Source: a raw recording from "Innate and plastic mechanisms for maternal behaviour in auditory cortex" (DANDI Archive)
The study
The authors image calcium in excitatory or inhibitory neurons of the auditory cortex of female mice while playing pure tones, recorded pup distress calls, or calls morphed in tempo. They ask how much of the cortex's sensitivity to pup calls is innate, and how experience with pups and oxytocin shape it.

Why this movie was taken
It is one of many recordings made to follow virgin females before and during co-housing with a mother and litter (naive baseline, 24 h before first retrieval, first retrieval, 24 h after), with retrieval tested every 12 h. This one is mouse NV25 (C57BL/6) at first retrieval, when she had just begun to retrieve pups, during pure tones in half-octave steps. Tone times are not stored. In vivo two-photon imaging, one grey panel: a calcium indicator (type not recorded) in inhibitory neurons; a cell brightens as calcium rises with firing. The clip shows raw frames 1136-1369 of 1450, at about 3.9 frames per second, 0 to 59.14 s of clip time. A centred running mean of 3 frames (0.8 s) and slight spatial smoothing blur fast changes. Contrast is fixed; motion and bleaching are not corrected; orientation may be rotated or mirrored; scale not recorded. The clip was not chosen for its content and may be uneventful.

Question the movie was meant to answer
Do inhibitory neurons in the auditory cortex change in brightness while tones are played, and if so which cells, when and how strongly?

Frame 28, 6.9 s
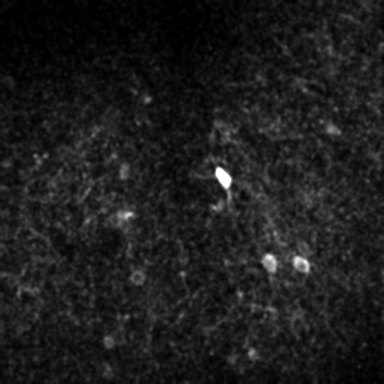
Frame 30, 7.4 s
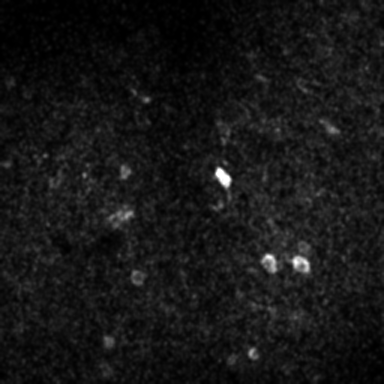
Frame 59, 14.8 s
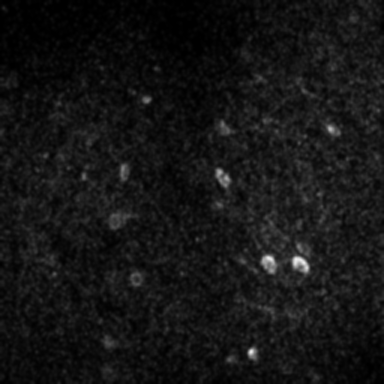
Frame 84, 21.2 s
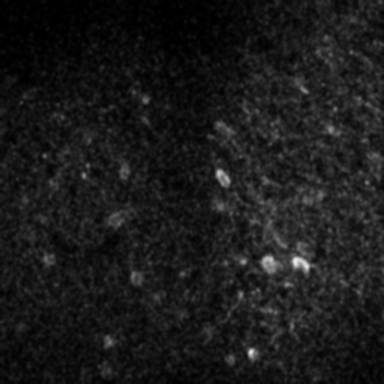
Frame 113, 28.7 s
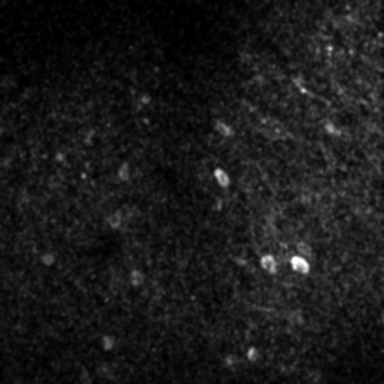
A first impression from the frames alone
A second group of inhibitory cells fires late, and only after events that fully load the middle neuron. Seen: this group brightens near 10.0, 43.8 and 54.0 s, after the three events in which the middle soma saturates completely (6.4, 42.2, 52.5 s). No comparable group rise follows the weaker events at 21.8 and 47.4 s; after the burst at 1.5 s only part of it rises, near 3.3 s. The notes describe the late group but not this dependence on the size of the first response. Inference: release from inhibition, slow recruitment, or an arousal response to effective tones; the cells could form two inhibitory populations active in sequence. The delay varies (about 1.5 to 3.5 s) and there are few events.

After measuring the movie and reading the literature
Some inhibitory cells light up after big responses
In one patch of mouse auditory cortex, five inhibitory cells that mostly ignored the immediate sound response brightened one to four seconds after two strong tone responses, and three of them did so after a third, but the set also lit up at other times and no equivalent set was found in two other tone recordings.

The claim needs four tests that cannot be run: tone order, behaviour, unsaturated brightness and the full recording. What follows is about 11 tone cycles in one field.

Inhibitory cells here behave in at least two ways. The middle soma, fine processes and neuropil brighten abruptly at about 1.3, 6.4, 21.8, 42.2, 47.4 and 52.5 s. These times fit a 20-frame grid shared with other tone recordings, so they are probably tone responses (inference).

Five scattered cells mostly stay out of these responses. All five rise after the 6.4 and 52.5 s events, three of five after 42.2 s, at lags of 1.3 to 3.3 s; the group mean rises 1.66, 1.24 and 0.65 dF/F against at most 0.25 in the other eight cycles. Flat reference cells exclude refocusing. Cells chosen from one effective event rise after the other two, and partners of cell 3 chosen blind from a recording 24 h earlier repeat two of three events.

The rule "only after events that fully load the middle neuron" is weaker. Neuropil responses at 21.8 and 47.4 s matched or exceeded that at 42.2 s without a late rise; only the clipped middle soma separates them. The group is also bright in the first 5 s, at 26.9 s and after 55.6 s without a fresh strong response. Against all six responsive cycles the timing of bouts is unremarkable (p 0.35).

Four core cells are mutually correlated between events and again a day earlier (r 0.33 and 0.50 against 0.05 and 0.07), so they look like a set with shared slow drive. Its cause is untested. Two other tone movies showed no equivalent late set, and wider partners chosen from the later part of the earlier movie did not carry the effect (p 0.24).

I favour a state-linked subset sometimes engaged by effective tones (about 50%). Image jitter, the only movement proxy, supports this little. Chance alignment (25%), release or slow recruitment (12%) and a frequency-specific late response (11%) remain.

Averaging over 0.8 s cannot make lags of seconds, but clipping and a 59 s excerpt could make a coincidence look like a rule. The nearest paper opened, PMC9279161, shows correlated, state-linked inhibitory subclasses in visual cortex; left as new are seconds-late bouts after some tones in one auditory field. PMC13326863 shows that particular tones can trigger whisking. The source paper could not be opened. This is a modest new case of a known kind.

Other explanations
1. Chance overlap of spontaneous bouts of one correlated group with three tones: 25%. For: three events picked post hoc, p 0.35 against all six responsive cycles, bouts at other times, 0 of 2 other tone movies. Against: leave-one-event-out holds in 3 of 3 folds and independently chosen cells repeat 2 of 3 events.
2. Suppression then release, or slow recruitment within the circuit: 12%. For: group cells are low around 6.4 s. Against: the fall of cell 3 at frames 21-25 begins about 2 frames before the middle cell rises (the 3-frame average limits this), as for decay from a high level; raw traces show no clear dip at 42.2 and 52.5 s.
3. Frequency-specific late or offset response: 11%. Cannot be tested, as tone order is not stored. Against: lag of 1.3-3.3 s varies.
4. Focus change, motion or processing: 2%. Reference cells stay flat.

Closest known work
Nearest opened: PMC9279161 (passages). In mouse V1, inhibitory cells of one subclass or type are more correlated with each other than across types and differ in their link to running and arousal. Same: correlated inhibitory subsets with slow shared activity. Differs, and what is left as new: auditory cortex, and bouts 1-4 s after some tone responses, in one field.
PMC13326863 (passages opened): certain frequency-level combinations trigger whisking at 67-100 ms, linked to pupil and auditory cortex activity. Differs: movement measured; no late inhibitory group in the passages read.
PMC4460767 (passages opened): VIP cells in A1 fire about 10 ms after PV cells; milliseconds, not seconds.
PMC8387235 (passages opened): same field of work, photometry; no match.
PMC6751373 (abstract only): movement activates VIP cells and alters auditory cortex. PMC8673837 (abstract only): cortical offset responses.

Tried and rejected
Strict per-cell late-window test: found 1 late cell in the main movie, failed its positive control, so its negatives were discarded. Suppression during events: not seen in raw traces at two of three events. Focus or drift: flat reference cells. Jitter as movement proxy: weak, not event-locked. Clustering the earlier movie: the wide clusters (15-24 ROIs, p <=0.001, from raw or high-passed traces) show a small contrast of 0.21-0.23; a 3-ROI cluster from the part after 23 s shows 1.05 (p 0.0005) at 6 and 8 clusters and is no longer listed at 10. Many clusterings were tried, so this is weak evidence. The earlier movie's lag test: neuropil-to-group correlation peaks at only 0.27 near +2 frames, no seconds-long delay.
Processing: the 3-frame (0.8 s) mean blurs timing and could shift onsets by a frame or so, but cannot create 1.3-3.3 s lags; display clipping hides the middle cell's true peak; the 59 s excerpt holds only 11 tone cycles of about 72, and can make a chance pairing look like a rule.

